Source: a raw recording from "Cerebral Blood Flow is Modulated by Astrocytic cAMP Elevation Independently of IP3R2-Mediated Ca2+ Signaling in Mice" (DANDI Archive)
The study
The authors express bPAC, a bacterial enzyme that makes cAMP under blue light, in mouse cortical astrocytes by AAV. They ask whether a rise in astrocyte cAMP changes vessel diameter, and whether that needs calcium release through IP3R2.

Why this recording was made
It is one of many. The collection varies pulse length (200 ms, 1 s, 3 s) and includes control mice; IP3R2 knockouts, startle and whisker stimulation are other comparisons. This one is a bPAC male, about 10 weeks, under ketamine-xylazine, given a 3 s blue pulse. Somatosensory cortex is seen from above with a one-photon macroscope. Left: fluorescence of a red astrocyte calcium indicator (brighter when calcium rises); vessels are dark, single cells unresolved. Right: smoothed change from the first 14 s, mid-grey none, white +37.3%, black -37.3%. Clip 0 to 89.4 s, 150 frames, 0.6 s apart, each averaging 3 raw frames; an excerpt of 1,600 raw frames. Blue light 14.2 to 17.2 s; the even flash then is light leak. Blood volume, movement and bleaching also alter brightness; motion and bleaching are uncorrected. Scale not recorded. Not chosen for its content; it may be uneventful.

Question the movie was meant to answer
Does the astrocyte calcium signal, or the appearance of the vessels, change after the blue pulse, and if so when, where and in which direction?

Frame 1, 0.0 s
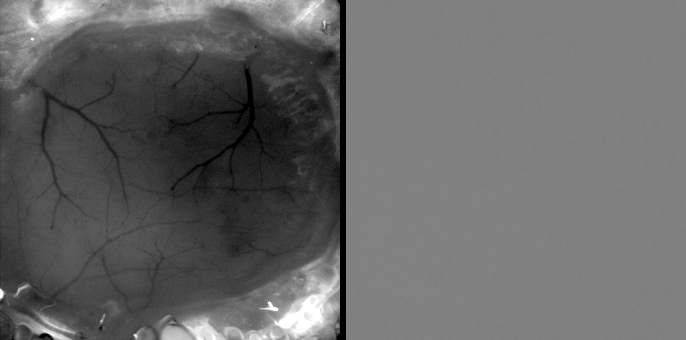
The astrocytes of this anaesthetised mouse's somatosensory cortex form a continuous network, too fine to resolve here, whose endfeet wrap the vessels and whose processes contact synapses. They raise cytosolic calcium largely by releasing it from the endoplasmic reticulum through IP3R2, often after noradrenaline arrives, and ketamine-xylazine should damp that drive. Their red indicator supplies the diffuse glow between the vessels, so each patch pools many cells and out-of-focus depth. The pial vessels stand out dark because blood carries no indicator and haemoglobin absorbs light. Two thick trees enter at one margin of the window and taper as they branch, while paler, thinner vessels cross elsewhere; contrast alone does not securely separate arteries from veins.

The blue pulse will ask whether cAMP made by bPAC inside astrocytes is enough to move their calcium or the calibre of these vessels. Astrocytes could act on vessel muscle through calcium-dependent messengers or through other cAMP-driven routes, such as metabolism or potassium handling.

For now the tissue is at rest: the change map is evenly grey over parenchyma and vessels, so no region departs from baseline. The uneven glow across the cortex probably reflects expression, illumination and window clarity, and says little about resting calcium.

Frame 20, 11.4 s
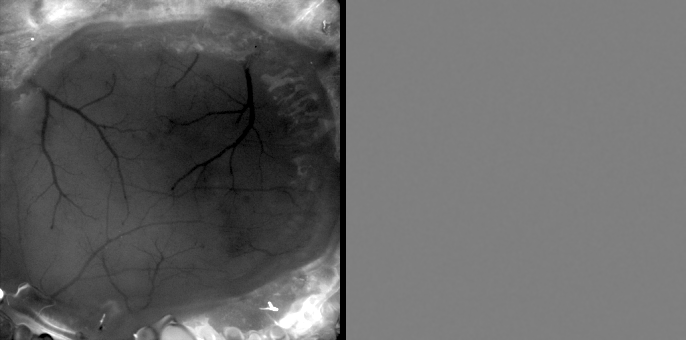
The astrocyte network stayed at rest through these 11 s: the change map remains uniformly grey, with no patch of cortex, vessel border or travelling front departing from baseline, and the pial trees keep the same outline and darkness. No calcium event large or synchronous enough to survive pooling over many cells occurred. That fits an anaesthetised cortex, where ketamine-xylazine probably holds back the noradrenaline bursts that set off widespread IP3R2-dependent release, though small events in single processes or endfeet would be averaged away here. Vessel muscle likewise shows no visible slow swing in tone, although calibre changes of a few percent would be hard to see at this magnification.

The map is referenced to these same seconds, so it would partly absorb any slow drift. Even so, its flatness shows that bleaching, movement and blood volume are steady on this scale, which gives the coming pulse a quiet baseline.

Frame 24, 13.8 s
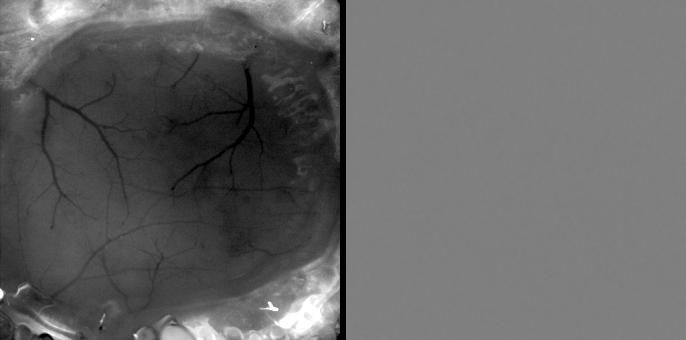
The astrocytes and vessels did not visibly change in the last seconds before the blue pulse: the change map stays evenly grey over cortex and pial trees, and the vessels keep their outline and darkness. So no widespread calcium rise or dilation was already under way, and a later departure could not simply be the continuation of one visible here.

Quiet calcium does not tell us the resting cAMP level, because the indicator does not report cAMP. In other preparations bPAC has low but measurable activity in the dark, so these astrocytes may already carry slightly raised cAMP, to which they have probably adapted. Once lit, bPAC should make cAMP within seconds, whereas any calcium or vascular consequence depends on slower downstream steps. During the light itself, leak will hide small early responses, so the informative period starts when the light goes off.

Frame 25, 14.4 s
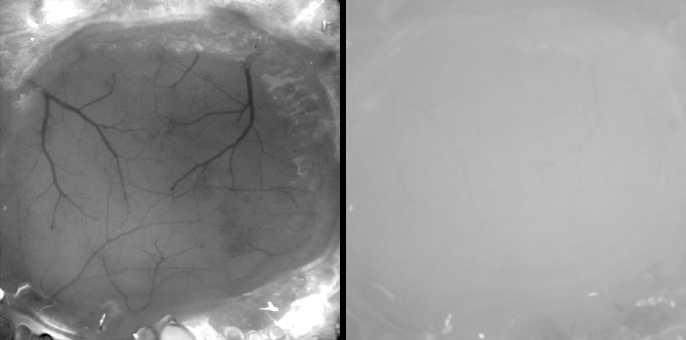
The blue light has just reached the astrocytes, so their bPAC should now be absorbing photons through its flavin and converting ATP to cAMP, most strongly in superficial cortex, where scattering and blood have removed least of the light. That step is invisible here. The whole field brightens within one 0.6 s step, cell-free margins included, and nothing spreads from a vessel or a patch of cortex. This is the expected light leak, not astrocytes releasing calcium in unison.

The pial trees appear faintly in the change map because they brighten slightly less than the cortex around them. Haemoglobin absorbs blue light strongly, so blood probably dims the added signal; the vessels keep their courses and show no obvious widening, and vessel muscle would be unlikely to respond this soon. A real early calcium change could be hidden beneath the leak, so neither a response nor its absence can be claimed yet.

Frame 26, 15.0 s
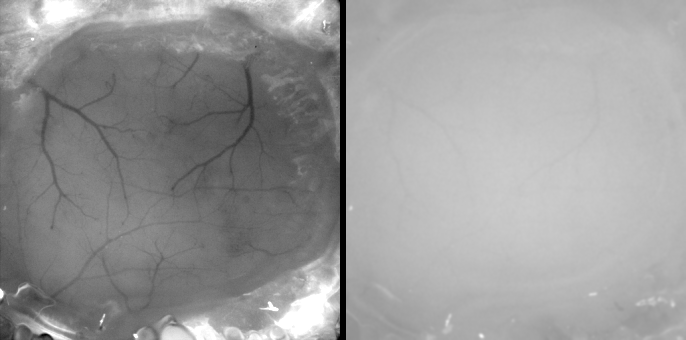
The astrocytes are probably beginning to respond. Between 14.4 and 15.0 s the cortex gains a further 3% or so of its resting brightness, while the rigid rim farthest from the labelled tissue stays level. Light leak must raise bone and brain together, so this extra is coming from the indicator within about a second of light onset. The gain is broad and smooth, with no focus, travelling front or band along the vessels, as expected if bPAC starts making cAMP in many lit astrocytes at once. Blue light could also act on the indicator directly, and one small step cannot separate the two.

The pial trees stand out a little more in the change map, because the blood in them carries no indicator and follows the cortex less. Dilation would darken vessel borders too, but the trunks and branches keep their width and course in the fluorescence view, so vessel muscle has not visibly relaxed or contracted.

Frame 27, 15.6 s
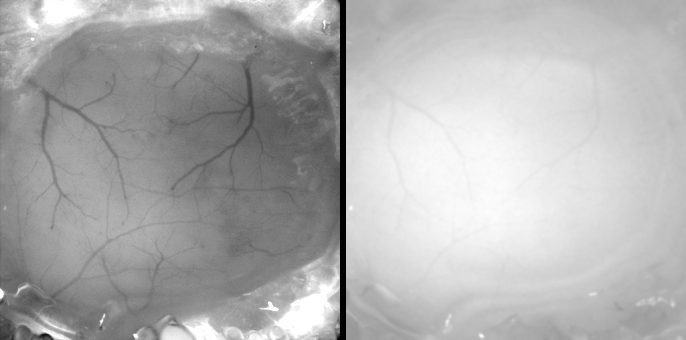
The astrocytes are now raising calcium across the window. About 1.4 s into the pulse, the cortex gains some 12% of its resting brightness in one 0.6 s step, the steepest so far, while the far rigid rim gains only about half a percent. The brightening is strongest across the centre and the well-labelled side.

The rise is broad, with no visible starting focus or travelling front. This suits bPAC making cAMP in many astrocytes at once, perhaps with PKA or Epac promoting IP3R2-dependent release, a guess this recording cannot test. In other work, blue light brightens some red indicators directly without calcium (PMC4846379). Against that here, a 200 ms pulse in this same mouse starts a similar rise at this same delay with the light already off, and a control mouse given 1 s of light is back at baseline by now.

The pial trees, and now a thinner vessel too, lag behind the cortex, as expected of indicator-free blood. Their outlines show no clear change in calibre, so vessel muscle has not visibly responded.

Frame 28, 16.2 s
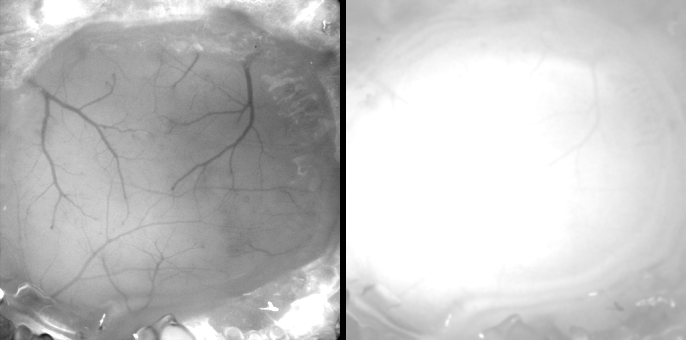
The astrocyte calcium rise continues strongly, though over most of the window it is no longer accelerating: the cortex gains about 10% of resting brightness in this step, slightly less than in the one before, and only the well-labelled side keeps its full pace. The cortex has passed the map's +37.3% ceiling from the centre to the well-labelled side, while the far rigid rim has barely changed. A slow start, a steep middle and an early bend would suit calcium-induced release through IP3 receptors that then limits itself as channels inactivate or stores empty, but that is a guess.

The astrocytes around the tree on the dimmer side respond less, perhaps because fewer carry bPAC or indicator, or less light reaches them. The edge of the saturated area follows this gradient, so it does not show a wave spreading from cell to cell.

The other pial tree disappears from the map because the signal is clipped there. In fluorescence both trees keep their width and course, so the calcium rise precedes any visible vascular response.

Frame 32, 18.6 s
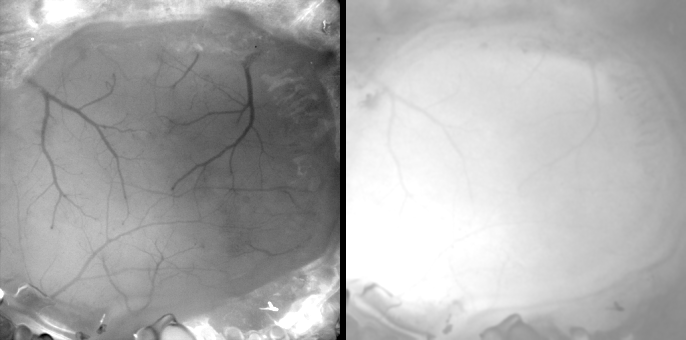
The astrocytes reach their calcium peak just as the light ends and hold it briefly. Raw brightness is greatest in the last lit frame, 16.8 s, then drops everywhere by 17.4 s, outer margin included, as the leak disappears. With the leak set aside, the tissue signal itself was still climbing at 16.8 s and peaks near 17.4 s, almost together across the cortex. The well-labelled side stays near 43% above baseline for about a second before easing to 40% by 18.6 s, while the dimmer side is near 20%. The clipped area shrinks toward that brightest region, as a graded signal falling below the ceiling would, without showing a retreating wave.

A peak that outlasts the light favours calcium, with SERCA and membrane pumps only now overtaking release. Comparisons agree: in this mouse, a 200 ms pulse drives a signal that is still near its peak now, more than 3 s into darkness, and a control mouse keeps no excess after 1 s of light. In purified R-GECO1, a red indicator that blue light does activate, the effect halves in about a second or less (PMC3586699).

The pial trees reappear in the map as weakly responding lines because clipping recedes. Their width and course look unchanged, so vessel muscle has not visibly dilated or constricted.

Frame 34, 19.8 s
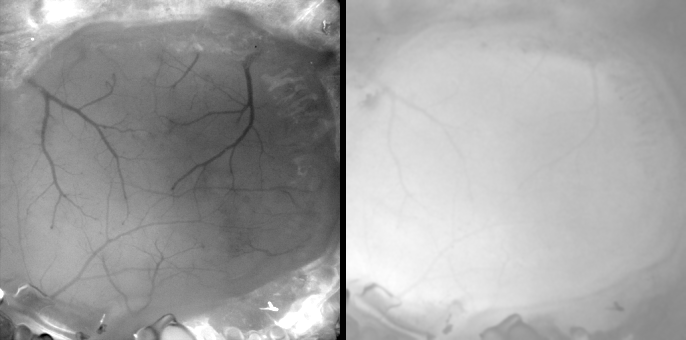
The astrocyte calcium signal is now falling steadily, 2 to 3 s after the light ended. The well-labelled side has dropped back below the map's ceiling, yet the cortex remains well above baseline. Strong and weak regions fade together, with no retreating front and no second rise.

SERCA and plasma-membrane pumps are probably clearing calcium faster than IP3 receptors release it. In hippocampal neurons, currents driven by bPAC-made cAMP take about 10 s to halve after a brief flash (PMC8522238), so cAMP may still be high in these astrocytes while their calcium falls. The signal therefore probably does not simply follow cAMP: release was brief and self-limiting, perhaps through IP3-receptor inactivation or partly emptied stores, neither of which is reported here.

More thin vessels emerge on the map as clipping ends. The pial trees keep their width, without darkened flanks to suggest dilation, so vessel muscle shows no visible response yet.

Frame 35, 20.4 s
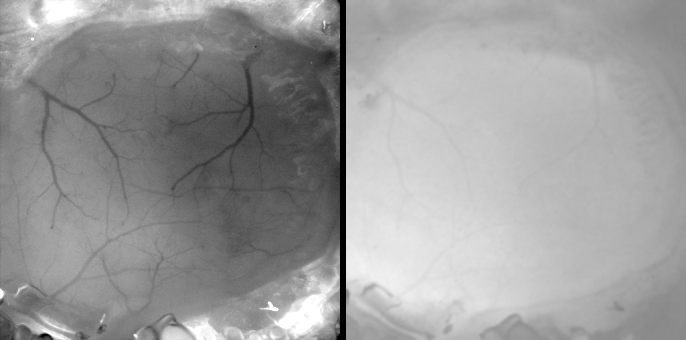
The astrocyte calcium signal is still falling about 3 s after the blue light ended, and no plateau or second rise has appeared. The map dims gradually across the whole cortex while the outer margin changes little. The well-labelled side remains highest, so the astrocytes appear to be returning together rather than passing activity from one region to the next. This suits pumps clearing calcium throughout the network.

No brighter band persists along the pial vessels, so the endfeet show no resolvable calcium signal outlasting that of the surrounding astrocytes. Most vessels keep their width to within a few percent. One trunk of the tree on the well-labelled side reads about 5% narrower, but its sister branch does not, so brighter tissue around it is a likelier cause than contraction of its muscle. Extra blood in small, unresolved vessels could absorb light and speed the dimming, but nothing here shows that. A slower vascular response to lingering cAMP remains possible.

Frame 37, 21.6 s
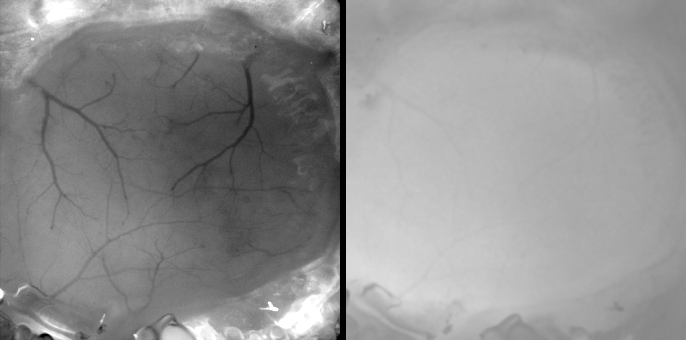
The astrocyte calcium signal keeps relaxing, about 4 s after the light ended, and still sits clearly above baseline across the cortex: about 23% on the well-labelled side and 11 to 15% elsewhere. It has roughly halved since its peak, and strong and weak regions have lost the same fraction, so the well-labelled side stays nearly twice as high as the dimmer side. Such a shared time course suggests that each region is running down its own calcium, probably through SERCA and plasma-membrane pumps, without handing activity on to neighbours. There is no second rise.

The pial vessels are fading from the change map along with the cortical signal. That supports reading their lines as indicator-free blood diluting the astrocyte response: a progressive dilation should instead make the vessels or their flanks darker relative to cortex. Their width in fluorescence also looks unchanged, so vessel muscle shows no resolvable change in tone, though any cAMP-driven effect could come later.

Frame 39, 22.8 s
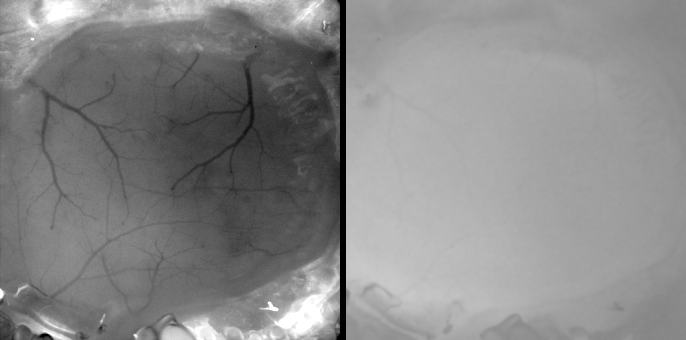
The astrocyte calcium signal is now about 5.6 s past the end of the light and still declining smoothly, with all regions of cortex dimming together. The well-labelled side, near 18%, is still about twice as far above baseline as the dimmer side. Neither a second rise nor a local flare interrupts the fall.

That uniformity is informative. In other in vivo work, widespread astrocyte calcium events often develop over seconds, and cells differ in when they start and stop. Here each region has relaxed on nearly the same course, with a half-time close to 4 s, as expected if light set off the astrocytes together and they clear calcium at similar rates. Pooling over many cells and depths would also hide differences between single astrocytes.

The pial vessels are almost lost from the change map and keep their width in fluorescence, so vessel muscle has neither visibly relaxed nor contracted, even though cAMP in the astrocytes is probably still raised.

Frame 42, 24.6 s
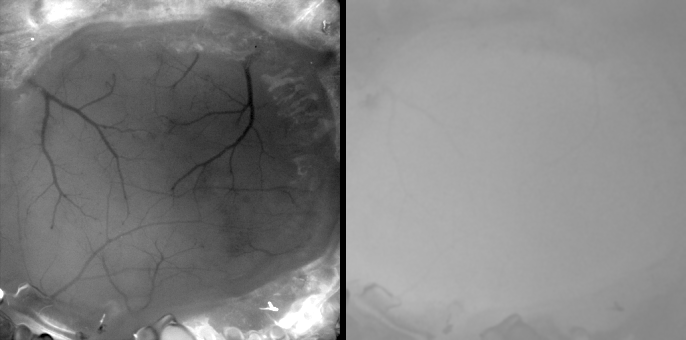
The astrocyte calcium signal is still relaxing 7.4 s after the light ended, in small steps shared by the whole cortex, and it remains above baseline with no second rise or local flare. The fall is becoming shallower: the well-labelled side is near 14% and the dimmer side near 7%, so the relative gradient is unchanged. Pumps are probably still working against a little continuing release.

The vessels hint at a difference. The pale, thin vessel on the well-labelled side keeps fading from the change map, as expected if its line was only indicator-free blood diluting the astrocyte signal. Faint lines along parts of the two dark pial trees stop fading and look marginally clearer by 24.6 s. Dilution alone should have faded them too, so these trees could be holding slightly more blood, perhaps because their muscle is relaxing. The difference is only about 0.2% of brightness, close to noise, it coincides with a small brightness step shared by the rigid margin, and no widening is visible in fluorescence, so dilation is only a weak possibility.

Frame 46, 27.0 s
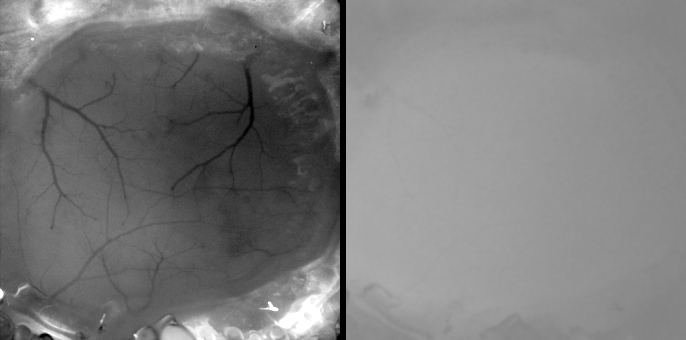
The astrocytes are still returning toward rest 9.8 s after the light went off. The whole cortex dims in small, shared steps, to about 11% above baseline on the well-labelled side and 5% on the dimmer side, and no second rise or local flare appears. Ten seconds of smooth, synchronous relaxation suits SERCA and membrane pumps clearing calcium that the pulse released in all regions together.

The hint that the dark pial trees were filling with blood has not held: their lines are fainter by 27.0 s, in step with the fading cortex, so early dilation loses support. The pale vessel on the well-labelled side keeps a faint line at 26.4 and 27.0 s that is no stronger, beyond noise, than at 24.6 s. No vessel visibly widens in fluorescence, so a response of vessel muscle to astrocyte cAMP remains unshown.

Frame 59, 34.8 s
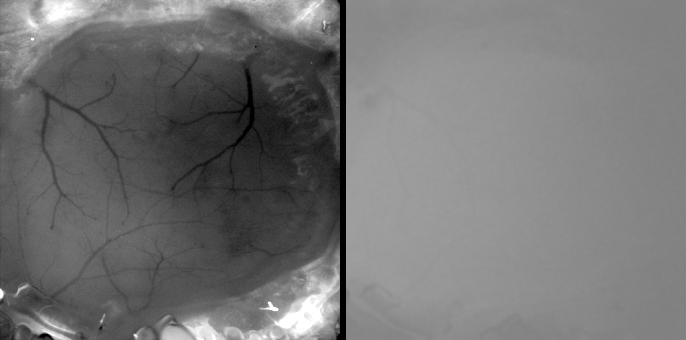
The astrocytes are settling into a slow tail of calcium recovery. Over these 8 s the typical cortex falls only from about 9% to 6% above baseline. At 34.8 s, 17.6 s after the light ended, the well-labelled side is still near 8% and the dimmer side near 3%. A steep early fall followed by this shallow one could mean that pumps have cleared most of the calcium while a little release continues. No second rise or local flare appears.

In neurons, currents driven by bPAC-made cAMP halve in about 10 s after a brief flash (PMC8522238), so cAMP production is probably waning here too, leaving phosphodiesterases to remove what remains. That makes this a plausible window for a delayed vascular effect, but none is resolved. Faint vessel lines come and go without strengthening. Rigid edges at the window margin leave similar outlines, because unlabelled cement, like blood, does not share the astrocytes' remaining excess. The pial vessels keep their width, giving no sign that their muscle has changed tone.

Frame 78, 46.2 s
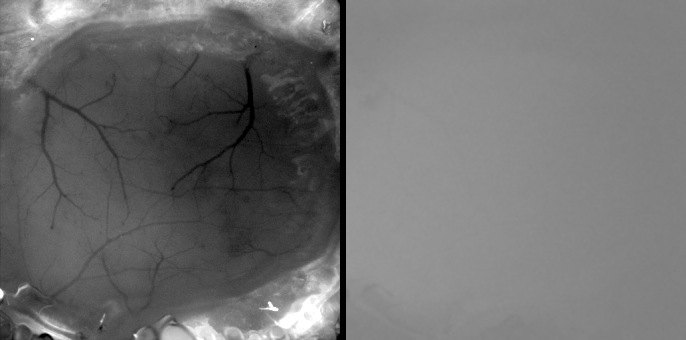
The astrocytes are still drifting back toward rest, but very slowly: over these 11 s the cortex dims only slightly and evenly, and 29 s after the light ended it remains about 4% above baseline, nearer 6% on the well-labelled side and under 2% on the dimmer side. No second rise, flare or spreading front interrupts the tail. A small, sustained calcium leak or influx probably still nearly balances the pumps. Uncorrected bleaching would pull the signal down, so the true residue may be somewhat larger: a control mouse without this response loses a little over 1% by this time.

bPAC has probably made little new cAMP by now, and phosphodiesterases should be bringing it down, although its level is unseen. The vessels show no response that outlasts noise: lines along the tree on the well-labelled side flicker and weaken slowly with the cortex. Its trunks keep their width, so vessel muscle has not visibly relaxed or contracted.

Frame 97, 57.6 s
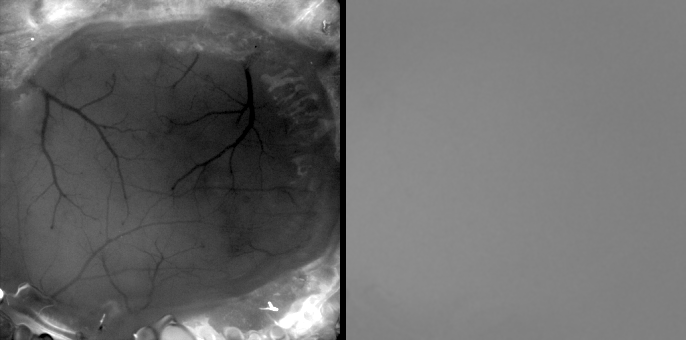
The astrocytes have almost returned to their resting signal, 40 s after the light ended. Over these 11 s the cortex dims by only about 2%, evenly and without a flare or second rise, leaving an excess of about 4% on the well-labelled side and almost none on the dimmer side. Any remaining calcium is being cleared about as slowly as before.

The faint trace at the root of the pial tree on the well-labelled side fades over the same seconds as the outlines of the rigid window edge. Cement, bone and blood carry no indicator, so each stands out only while labelled tissue around it is brighter, and each fades as that excess drains. Their shared course further weakens the case that the vessel lines were blood filling. The vessels now leave almost no mark on the map and keep their width, so their muscle shows no resolvable late response, although changes of a few percent in calibre could be missed.

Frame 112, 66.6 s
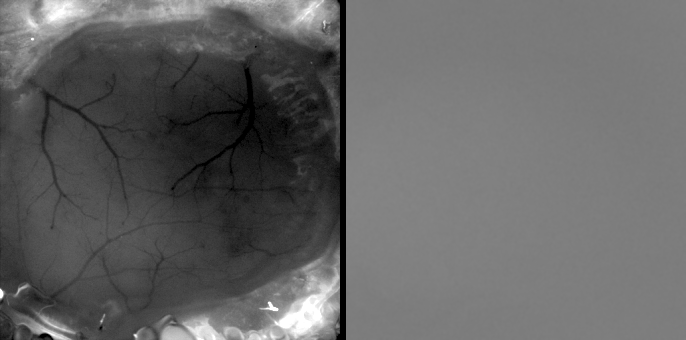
The astrocytes are now back at, or within about a percent of, their pre-pulse signal, 49 s after the light ended. The last small excess drained evenly over these 9 s, with no flare, front or second rise, and only a trace remains on the well-labelled side. Because bleaching is uncorrected, this match to baseline may hide a slight residue of raised calcium: a control mouse without the response has drifted down by nearly 2% at this time. The opposite upper edge now looks marginally below baseline, which bleaching would more readily explain than calcium falling under its resting level.

By now phosphodiesterases have probably removed most of the bPAC-made cAMP, though this is unseen. A recovery that ends near rest fits nearly complete calcium clearance, with stores probably refilled.

The pial vessels keep their width as far as this view resolves and leave no clear lines on the map, so vessel muscle shows no resolvable delayed dilation or constriction.

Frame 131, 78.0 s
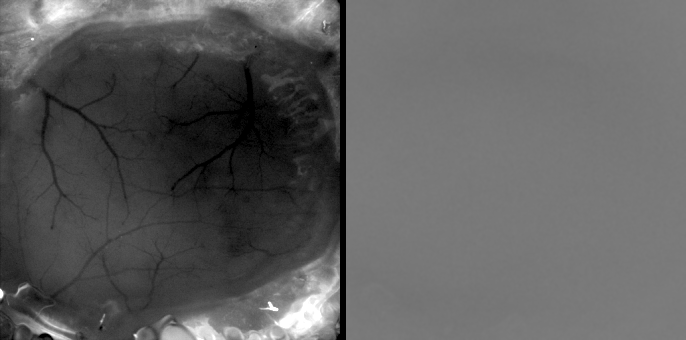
The astrocytes have finished their visible recovery. About 61 s after the light ended, the cortex has slipped to about 2% below its pre-pulse level, slowly and almost evenly, with no flare, front or second rise. An active fall in calcium is possible, but the bone and cement margins drift down by about 1% too, and a control mouse shows a drift of similar size, so bleaching or slightly weaker illumination is likelier. A small gain in blood volume would also darken cortex, but should not dim the margins.

The faint darker band near the upper edge of the window deepens to about 3% below baseline. It is a lasting local change, and bleaching, local blood or fluid could each cause it. The thin bright arc along the rigid lower edge is simpler: the labelled tissue beside the unlabelled cement has now fallen below baseline, so the cement stands out in reverse.

The pial trees and thinner vessels leave no lines on the map beyond noise, so vessel muscle still shows no resolvable delayed change in tone. Any cAMP left in the astrocytes, which is unseen, is producing no visible late calcium rise or vascular effect.

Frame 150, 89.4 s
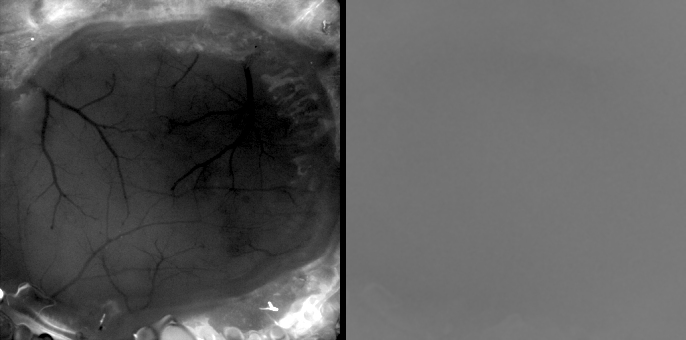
The astrocytes stay quiet to the end of the clip, 72 s after the light went off. Their signal slips about another 1.5%, to 3 to 4% below its pre-pulse level, slowly and with no flare, front or second rise; the band along the upper edge stays lowest. Gradual bleaching is the likeliest main cause, since a control mouse drifts down by nearly as much, though a slight calcium undershoot or a small gain in blood volume cannot be excluded. The pial trees and thinner vessels leave no clear lines on the map, so vessel muscle shows no resolvable late change in tone.

Over the whole recording, the astrocyte calcium signal rose broadly within about a second of light, most on the well-labelled side, peaked near 17.4 s, halved in about 4 s and took about 50 s to return. That suits bPAC-made cAMP promoting calcium release. Direct activation of the indicator is unlikely to explain it, because a control mouse shows no lasting signal after a 1 s pulse and this mouse responds for seconds after a 200 ms one. IP3R2 knockouts would test the release route. The vessels' apparent stillness rules out large dilation or constriction, but changes of a few percent would escape this view.

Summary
Astrocytes wrap cortical vessels with their endfeet and raise calcium partly through IP3R2. Here blue light should drive bPAC to make cAMP, which could promote that release or act on vessel muscle by other routes. The cAMP itself is never seen.

The network and pial vessels were quiet until the pulse. Leak lifted bone and brain together at 14.4 s, then stayed level, while the cortex kept climbing from 15.0 s, most steeply around 15.6 s. With leak set aside, the tissue signal peaked near 17.4 s, about 33% above baseline in typical cortex and 43% on the well-labelled side. It halved in about 4 s everywhere, then fell slowly, reaching roughly baseline near 66 s and 3 to 4% below it by 89.4 s, probably mainly through bleaching.

The change was broad, without a wave or second rise. It is best read as astrocyte calcium released and then cleared by pumps. The vessels kept their course and showed no consistent change in width.

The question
The movie answers this in part. The astrocyte channel clearly rises: compare 0.0 s with 21.6 s, when leak is gone but the cortex is still 11 to 23% up, and 34.8 s, when 3 to 8% remains. The direction is upward across the cortex, greatest on the well-labelled side, starting within about a second of light and returning near 66 s. Leak hides the very start. Direct photoactivation of the indicator is unlikely: a control mouse given 1 s of light returns to baseline as soon as it ends, while this mouse, given 200 ms, keeps brightening to about 18 s. The control's pulse was shorter than the one here and its indicator level is unknown, so this is strong but not final. Whether the calcium needs IP3R2 is not tested.

No lasting change in vessel appearance is resolved from 17.4 to 89.4 s. Vessel lines in the map faded in step with the cortex, as unlabelled blood should. Widening of about 10% would have shown; changes of a few percent could be missed, especially late on the dim side, where the display floor hides the trunk.

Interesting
1. A 15-fold shorter pulse in the same mouse gives a response at least as large (about 38% against 30% on average), with a similar onset. The astrocytes may respond in a nearly all-or-none way, because bPAC, its effectors or calcium release saturates; recording order or partly emptied stores could also contribute. One pair is low confidence. Graded pulses in random order, with a cAMP sensor, would test it.

2. The signal decays fast, then slowly, and the fast half-time is the same in strong and weak regions. Pumps of similar capacity working against a small lingering release would fit. The shape is certain, the cause is not. Blocking store refilling or calcium entry would separate them.

3. The fractional rise is about twice as large on the well-labelled side, and this ratio holds through the fast decay. More bPAC, more light, or less unlabelled background could explain it. Mapping blue light and staining for bPAC and indicator would test this.

4. The large calcium signal is accompanied by no resolved change in vessel calibre. In other work, light-driven Gq calcium in astrocytes also left arteriole diameter unchanged (PMC10487464), though anaesthesia or a small effect could explain the result here. Two-photon diameter and endfoot recordings, awake and anaesthetised, would test it.

